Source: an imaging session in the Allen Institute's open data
# Somatostatin cells that an eye movement can switch on, and one that works in reverse

Six minutes into this recording, a mouse was watching the same photograph flash again and again, and three inhibitory cells in its visual cortex were ignoring it. Then its eye jumped sideways. All three began to answer every flash. Eight seconds later the eye jumped back, and they fell quiet. Nothing on the screen had changed.

These were somatostatin (Sst) interneurons, often pictured as broad poolers of the activity around them. In this patch of cortex they were particular. Eight of ten cells were driven by vision, and most of their responses depended on where the eye pointed. Five of the eight answered the training pictures only weakly on average, yet peaked about ten times higher during a film. A ninth cell worked in reverse: it burst as the pupil began to widen, and pictures held it back.

## The circuit and the experiment

Other work has established the wiring (reviewed by Yavorska and Wehr, 2016). Sst cells in the upper cortical layers collect excitation from surrounding pyramidal cells and return inhibition to their dendrites. The synapses that excite them facilitate, growing stronger during a train of spikes, so Sst cells are recruited best by strong, sustained activity. They also inhibit, and are inhibited by, interneurons that express vasoactive intestinal peptide (Vip).

The ten cells lay in one plane of primary visual cortex, 275 µm deep, in about the lower part of layer 2/3. They carried the calcium indicator GCaMP6f, and their activity is given as the percentage rise in fluorescence (ΔF/F). The mouse, a head-fixed six-month-old male, had seen the same eight photographs in 17 earlier sessions. For an hour, a picture flashed for 250 ms every 750 ms, and the mouse earned water by licking when it changed. A few flashes were omitted. Five minutes of grey screen came before and after the task, and ten showings of a 30-second film ended the session.

This mouse walked for only 4% of the task, typically at just 2 cm/s, so the session shows cortex in a sitting animal. For 40 minutes it worked impulsively, starting a bout of licks about every 4.6 s. It caught 65 of 104 changes, but also licked at 6 of 15 sham changes. In the last 20 minutes it all but stopped, catching 4 of 115.

## 1. Eight cells share a taste in pictures

Three cells responded strongly, by 20%, 53% and 129% ΔF/F on average to their best pictures. Their signals reached half height 100 to 130 ms after the picture appeared. Five more responded weakly, by 4 to 7%, and kept their preferences when the glow of the surrounding fibres was fully removed. All eight were close to silent on the grey screen, and none was excited by an omitted flash.

The eight largely agreed about which pictures mattered, with a mean correlation of 0.60 between their preferences (0.49 without the glow). The most effective picture, here called A, drove them to 84% of their individual best responses, and the runner-up, B, to 70%. The least effective reached 4%. Equally familiar pictures thus recruited very unequal amounts of Sst activity, probably because some placed richer structure in the part of the visual field that this patch serves.

## 2. Eye position matters about as much as which picture is shown

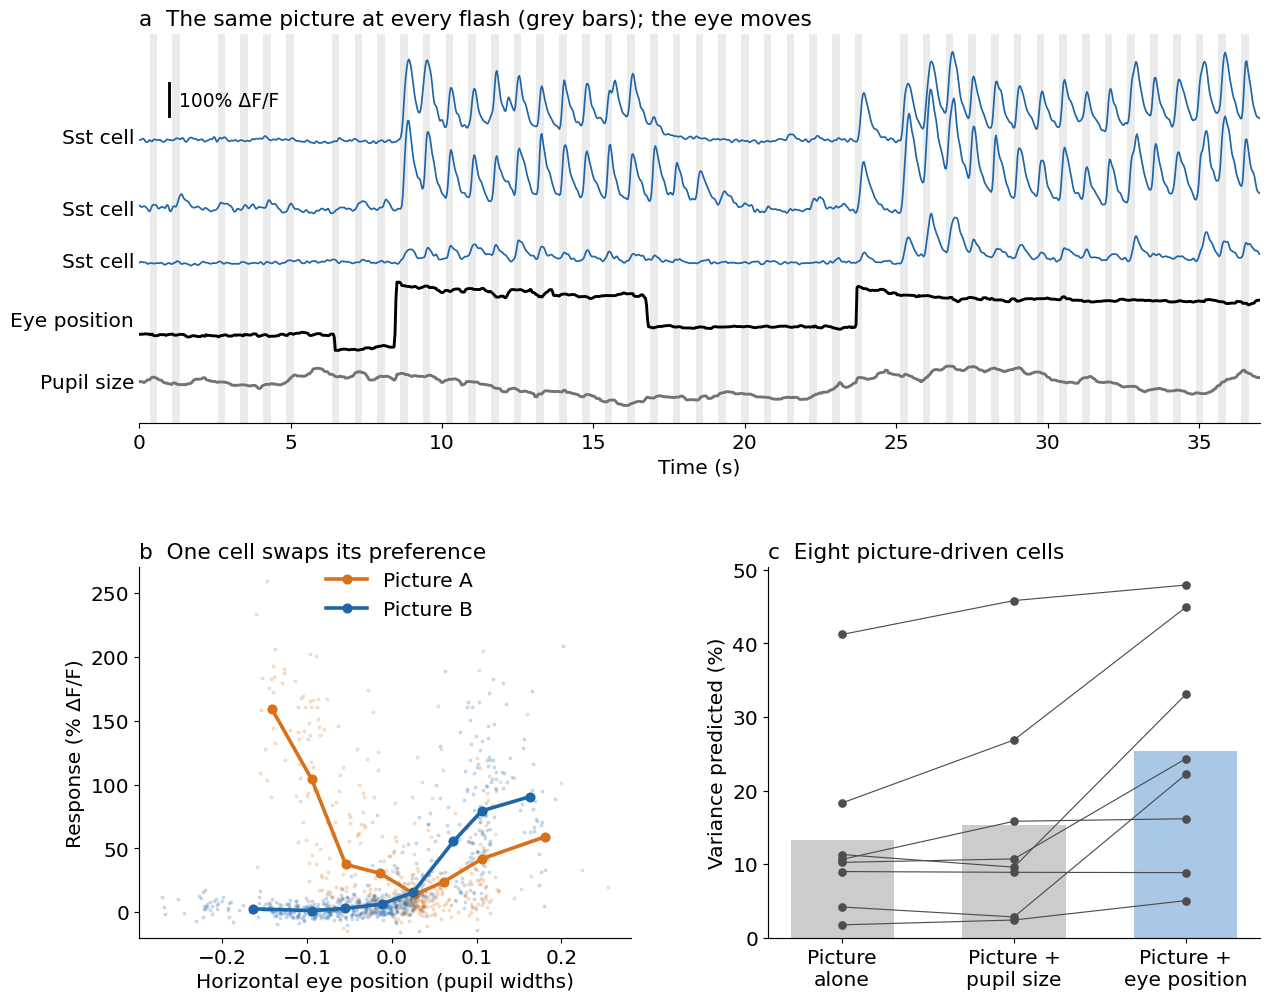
The eye made about 110 rapid sideways jumps, or saccades, during the task and drifted slowly between them. It mostly stayed within a range of just over a quarter of the pupil's own width. The jump in the opening episode was unusually large, but the next two were no wider than that range, and they turned the cells off and on again (panel a).

Eye position could also reverse a preference (panel b). With the eye toward one end of its range, one cell gave 126% ΔF/F to picture A and 2% to picture B. Toward the other end, it gave 42% to A and 78% to B.

Across the eight cells, the identity of the picture predicted 13% of the flash-to-flash variance in held-out stretches of the session. Picture and eye position together predicted 25%, whereas picture and pupil size predicted 15% (panel c). Eye position improved the prediction in seven cells and more than doubled it in five. It did not dominate everywhere: in two of the three strong cells, pupil size did about as well.

Slow drift of the recording cannot explain this, because responses changed abruptly. Across 95 saccades made while one picture was repeating, the change in response followed what eye position predicted (correlation 0.56, far beyond chance). A jolt of arousal with each saccade cannot explain it either. Where the new position predicted a large fall, the response fell in 82% of cases. The dependence remained when the mouse was neither walking nor licking. On the grey screen, eye position shifted these cells' signals by only about 1%.

The probable mechanism is ordinary vision. An eye movement slides the photograph across the retina and brings different edges and textures into the receptive fields of the pyramidal cells that feed each Sst cell. That would explain why the same movement helps one picture and hurts another. Whatever pooling these cells do, it seems to leave them sensitive to the placement of a scene, so that part of what looks like noise in their responses reports a shifted image.

## 3. A new picture has its largest effect on the second to fourth flash

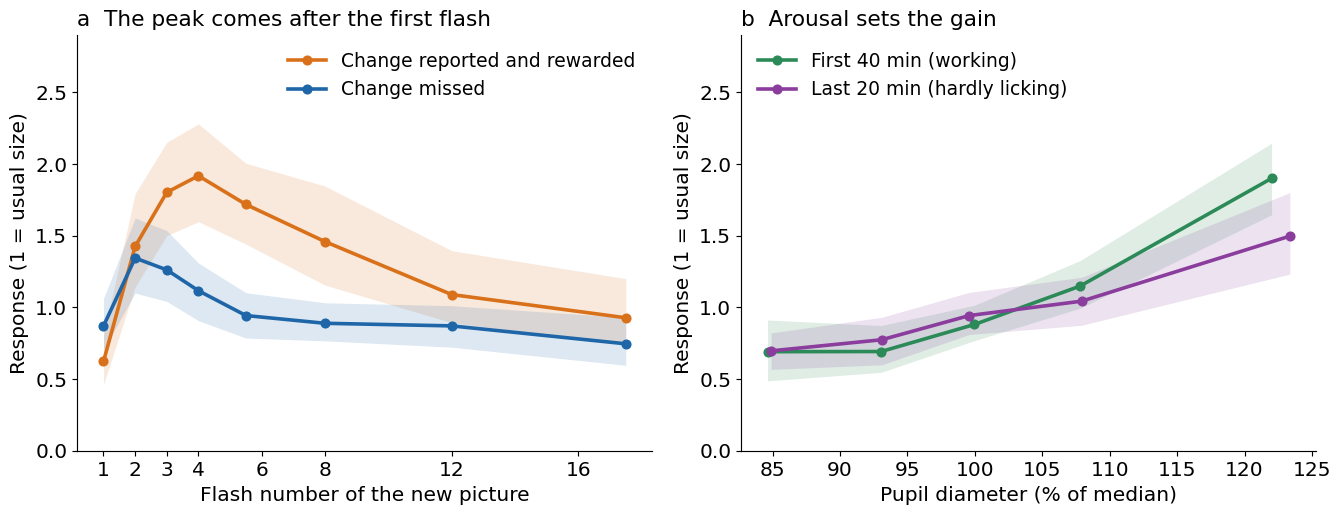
The three strong cells did not respond most to the change itself (panel a; shading shows 95% intervals). For the same picture and eye position, the first flash evoked only 55% of the response to flashes two to four (95% interval 46 to 66%). From the tenth flash on, the response was back down to 60% of that peak, indistinguishable from the first. Their activity therefore came as a delayed swell, which began after the mouse's typical reaction time of 0.46 s had passed.

After rewarded changes the swell was steeper and longer, and the first flash gave 36% of the later response. Much of that extra swell went with the pupil, which started narrow and widened by about a fifth over the next three seconds. The peak itself was not reliably higher than after changes missed during the working 40 minutes. Nor did the swell need a reward. After missed changes the pupil stayed flat, and the first flash still gave only 70% (57 to 85%). A single omitted flash did not reliably reset the response.

One candidate mechanism is facilitation of the cells' excitatory inputs, followed by slower adaptation of the pyramidal cells that supply them. In layer 4, Sst activity is known to grow with familiarity and to take time to emerge after a stimulus begins (Hayden and colleagues, 2021). The indicator may also contribute, since leftover calcium can magnify the next response. Among flashes that began from near-resting calcium the effect shrank, and the first gave about three-quarters of the later response in each cell. The later decline is harder to blame on the indicator, but the size of the initial rise in spiking is uncertain.

## 4. Gain follows arousal, whether or not the mouse is working

The same three cells responded 2.6 times more strongly in the widest fifth of pupil sizes than in the narrowest (2.1 to 3.2; panel b above). The ratio was still 2.3 with walking and licking excluded. Most of the gain came at the wide end of the range. The rare spells of walking raised responses about 2.5-fold, but only 1.25-fold at equal pupil size. The weak cells gained less from a wide pupil, about 1.6-fold.

Giving up the task made little difference. Responses in the working 40 minutes were 1.14 times those in the idle last 20 (0.92 to 1.39). Mean pupil size was nearly the same in the two periods, and a wide pupil still doubled the response in the idle one. If the pupil gauges alertness, these cells followed how alert the animal was far more than whether it was trying to earn water.

On the grey screen a wide pupil did not activate them, so arousal seems to amplify visual drive without supplying drive of its own. This parallels running, which boosts Sst cells during visual stimulation but has little effect in darkness (Pakan and colleagues, 2016). Stronger pyramidal input, direct neuromodulation and the extra light that a wide pupil admits could all contribute, and this recording cannot separate them.

## 5. A film drives the cells that the pictures rarely reach

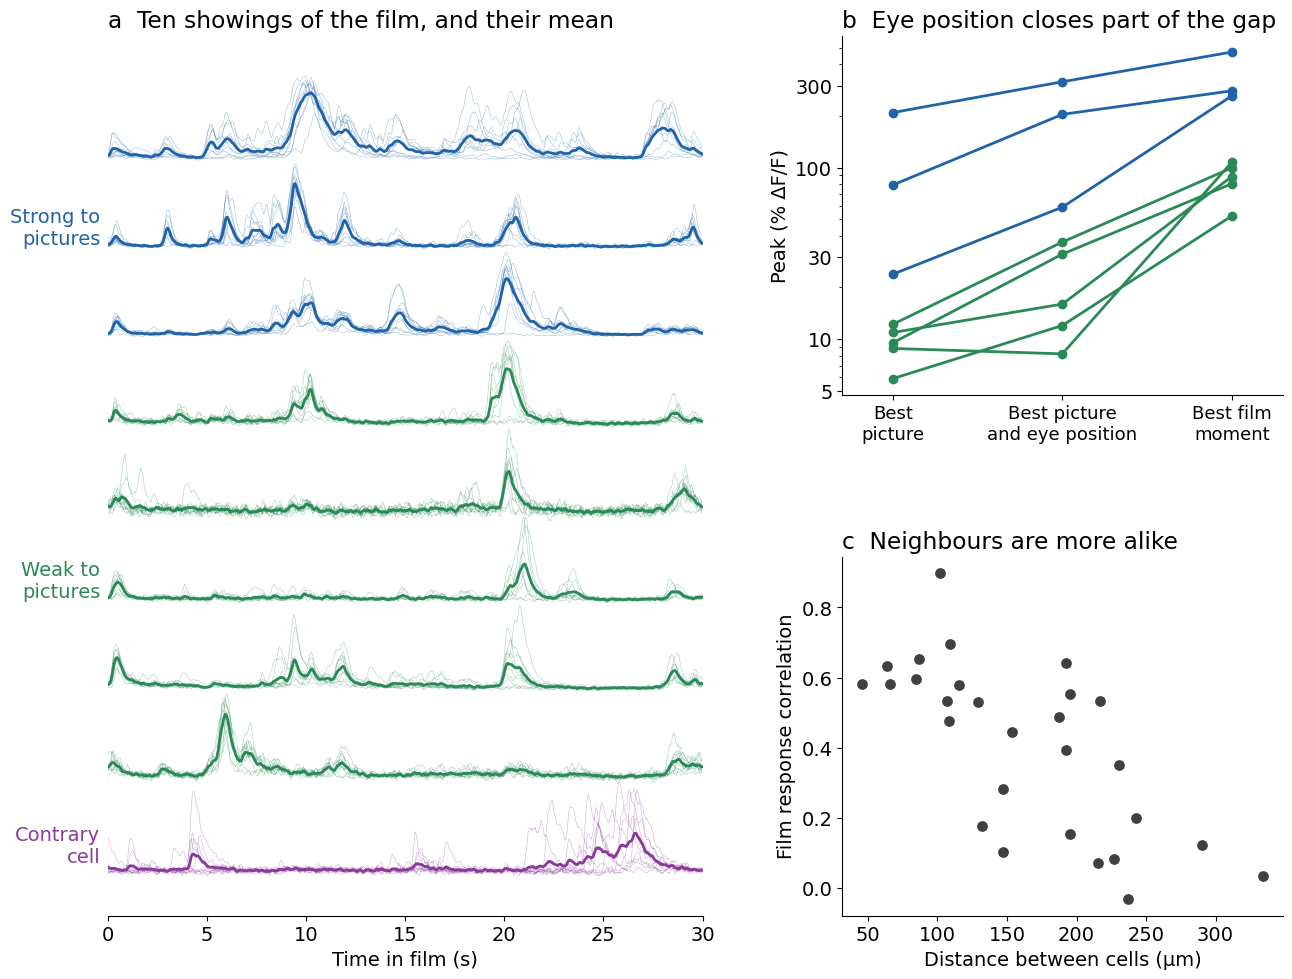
The five weak cells were capable of large responses. Their best pictures raised them to average peaks of 6 to 12% ΔF/F above rest. Their best moments in the film raised them to 52 to 107%, which is 8 to 12 times more (panel b). The strong cells gained 2 to 11 times. All eight repeated their patterns from showing to showing, with correlations of about 0.5 to 0.8 (panel a, each cell scaled to its own peak).

Part of this gap arose because the eye was seldom in the right place. In the most favourable fifth of eye positions, pictures raised four of the weak cells to 12 to 37%, and the film's advantage shrank to about three- to sixfold. Two of them, including the lowest blue trace in the opening episode, occasionally exceeded 100% to picture B. Only one gained nothing from eye position. Averaged over time, the five were three to seven times more active in the film than in the task.

Arousal does not account for the gap. In the last two showings the pupil was narrower than its task median, yet the weak cells still responded at least six times more than to their best pictures. Nor is it only that calcium has longer to accumulate during a film: their steepest quarter-second rise was four to nine times their flash response.

Eye position seemed to matter in the film too. During one showing the eye sat far to one side, and the eight cells fell to 38% of their usual activity, although the pupil was of ordinary size.

Neighbours responded to the film more alike than distant cells did (panel c). Pairs closer than 150 µm had a mean correlation of 0.53, against 0.29 for pairs farther apart. The trend held when any one cell was left out and when the surrounding glow was removed. Picture preferences showed no such gradient. Shared flash-to-flash fluctuations, with a mean correlation of 0.20, declined only slightly and unreliably with distance.

Nearby Sst cells probably sample overlapping sets of pyramidal cells, and so overlapping parts of the scene. Continuous motion should also suit facilitating synapses better than brief flashes do. But the film was less familiar than the pictures and offered many more scenes, so its advantage cannot be assigned to motion alone.

## 6. One cell bursts as the pupil starts to widen, and vision holds it back

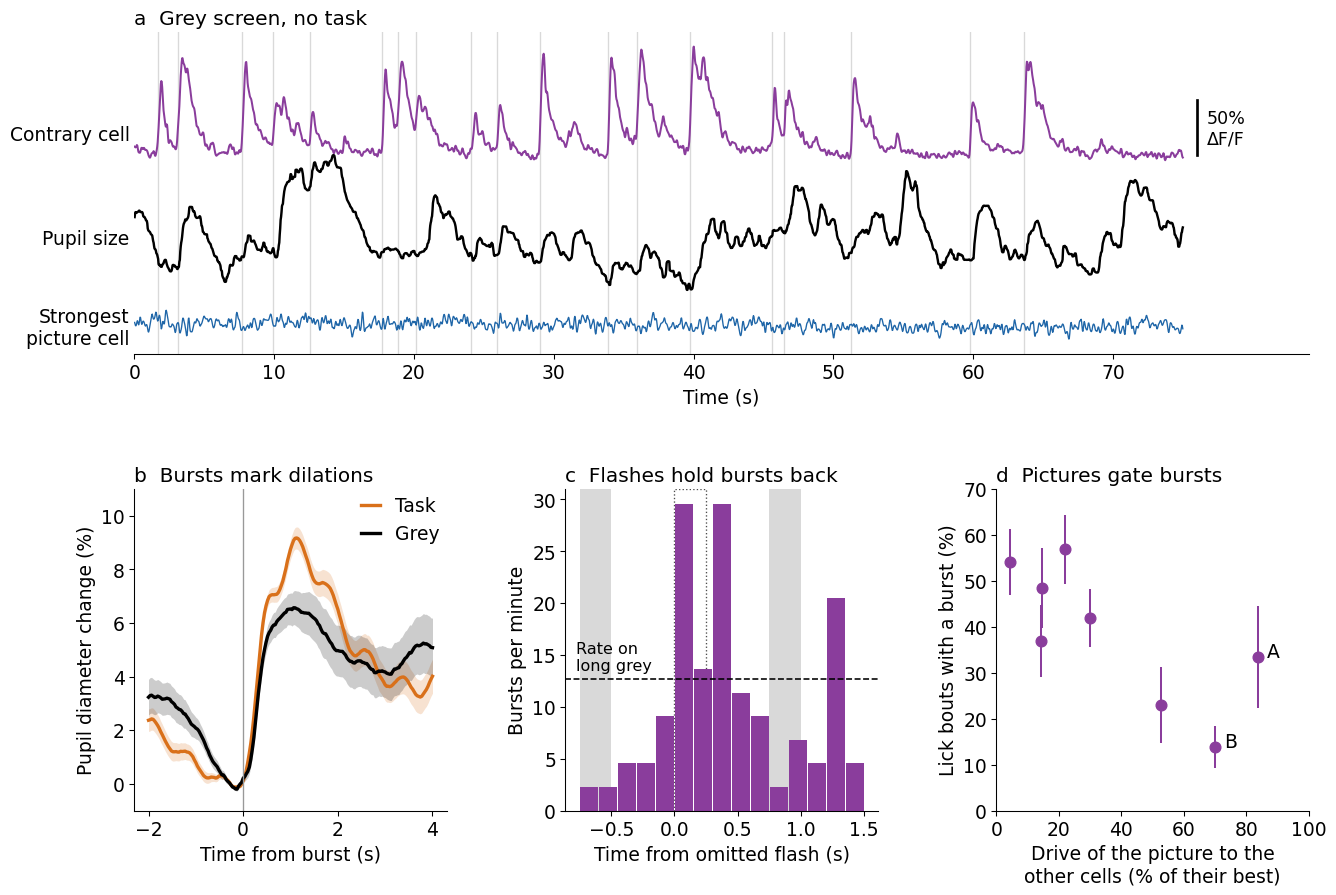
The contrary cell was busiest when there was nothing to see (panel a). It produced 633 large calcium transients, here called bursts: 12.7 a minute on the grey screen, 8.0 during the task and 4.6 during the film.

Bursts marked the start of small arousals (panel b). The pupil widened after 85% of them, against 45% of random moments, by an average of 8% in diameter within about a second. Conversely, a burst accompanied just over half of brisk dilations on grey and a third in the task. The cell's inferred firing led the fastest widening by roughly 0.13 s. It tracked the rate of dilation (correlation 0.36 on grey) and was unrelated to pupil size itself (0.03). The coupling was as strong without licking or walking, and the other cells showed no simultaneous rise, which argues against movement of the brain. Sustained walking actually went with fewer bursts, about 3 a minute.

Each flash briefly closed a gate on this cell. Bursts began at 3 a minute during and just after a picture, and at 13 a minute late in the grey gap. When a flash was omitted, the chance of a burst in that cycle rose from 10% to 21% (panel c; grey bars are flashes). This looks like a signal of surprise, but release from suppression could explain most of it. The rate over an omitted cycle, 17 a minute, was not reliably above the rate on a long grey screen, although its first half second ran higher.

The gate closed harder for some pictures. Bursts came 14.5 times a minute while the picture that drove the other cells least was repeating, no fewer than on grey, and about twice a minute with picture B. Lick bouts, which came with a pupil dilation, give a natural test (panel d). They were accompanied by a burst 47% of the time during the three least effective pictures and 20% of the time during the three most effective, although the pupil widened just as much. In the film, 17 of 23 bursts fell in the third of the clip when the other cells were quietest.

A reasonable guess is that this cell receives visually driven inhibition together with a brief input tied to arousal, or to face movements, which were not measured. Rapid dilations are known to accompany activity in cortical noradrenaline axons (Reimer and colleagues, 2016). Its Sst neighbours are tempting as the source of the inhibition, but the evidence is mixed. During and just after a flash, the three pictures that drove them best allowed 1 burst a minute, against 4 for the weakest three. Yet the most effective, picture A, allowed a middling 7 a minute once the gaps are counted. And for a given picture, their strength on one flash hardly predicted whether a burst followed (correlation −0.04).

Suppression by familiar pictures and activity during omissions are known features of Vip cells in this task (Garrett and colleagues, 2020), which makes this an unexpected cell to find in an Sst mouse. It may be an unusual Sst subtype or a stray member of another class. A few percent of the cells labelled in this mouse line are fast-spiking interneurons (Hu and colleagues, 2013), and activity alone cannot establish a cell's identity.

## 7. The contrary cell fires around a lick, while the strong cells give no warning

The mouse made 327 well-separated lick bouts that no picture change had prompted. The three strong cells' response to the last flash before the lick was 1.02 times its usual size (0.89 to 1.14). Their response just before a real change did not distinguish hits from misses either, though that comparison is imprecise.

The contrary cell slowed and then fired. From 2 s to 0.5 s before the first lick it produced 3.3 bursts a minute, against 5 to 6 in other pauses between licks. In the final quarter second the rate leapt to 36. Altogether 39% of bouts came with a burst, against 15% at matched moments in the flash cycle.

It is unlikely to be issuing a command. Half of those bursts began after the tongue touched the spout, and the cell burst just as often once the mouse had given up the task. More probably the animal passed through a lull and a small arousal every few seconds. That arousal would widen the pupil and excite this cell and, while the mouse still wanted water, often release a lick.

## The tenth cell, and what the patch does as a whole

One cell had no flash or film response that could be told apart from the fibres around it. It did produce 64 sporadic transients during the task, mostly when the pupil was wide, and 27 of them came, in clusters, during the picture that drove the others least. It may be a second cell that vision suppresses. Its transients dwindled almost to nothing over the session, so it may also have slipped out of focus.

Ten cells in one mouse cannot give the proportions of these types, and the pyramidal cells they inhibit were not recorded. Within those limits, most Sst cells here probably signalled how strongly the current retinal image drove their neighbourhood, and scaled that signal with alertness. If their calcium reflects their output, inhibition of the surrounding dendrites is rearranged when the eye moves, swells for a few seconds after a scene changes, and is several times stronger during a film than during the task on which this mouse was trained.

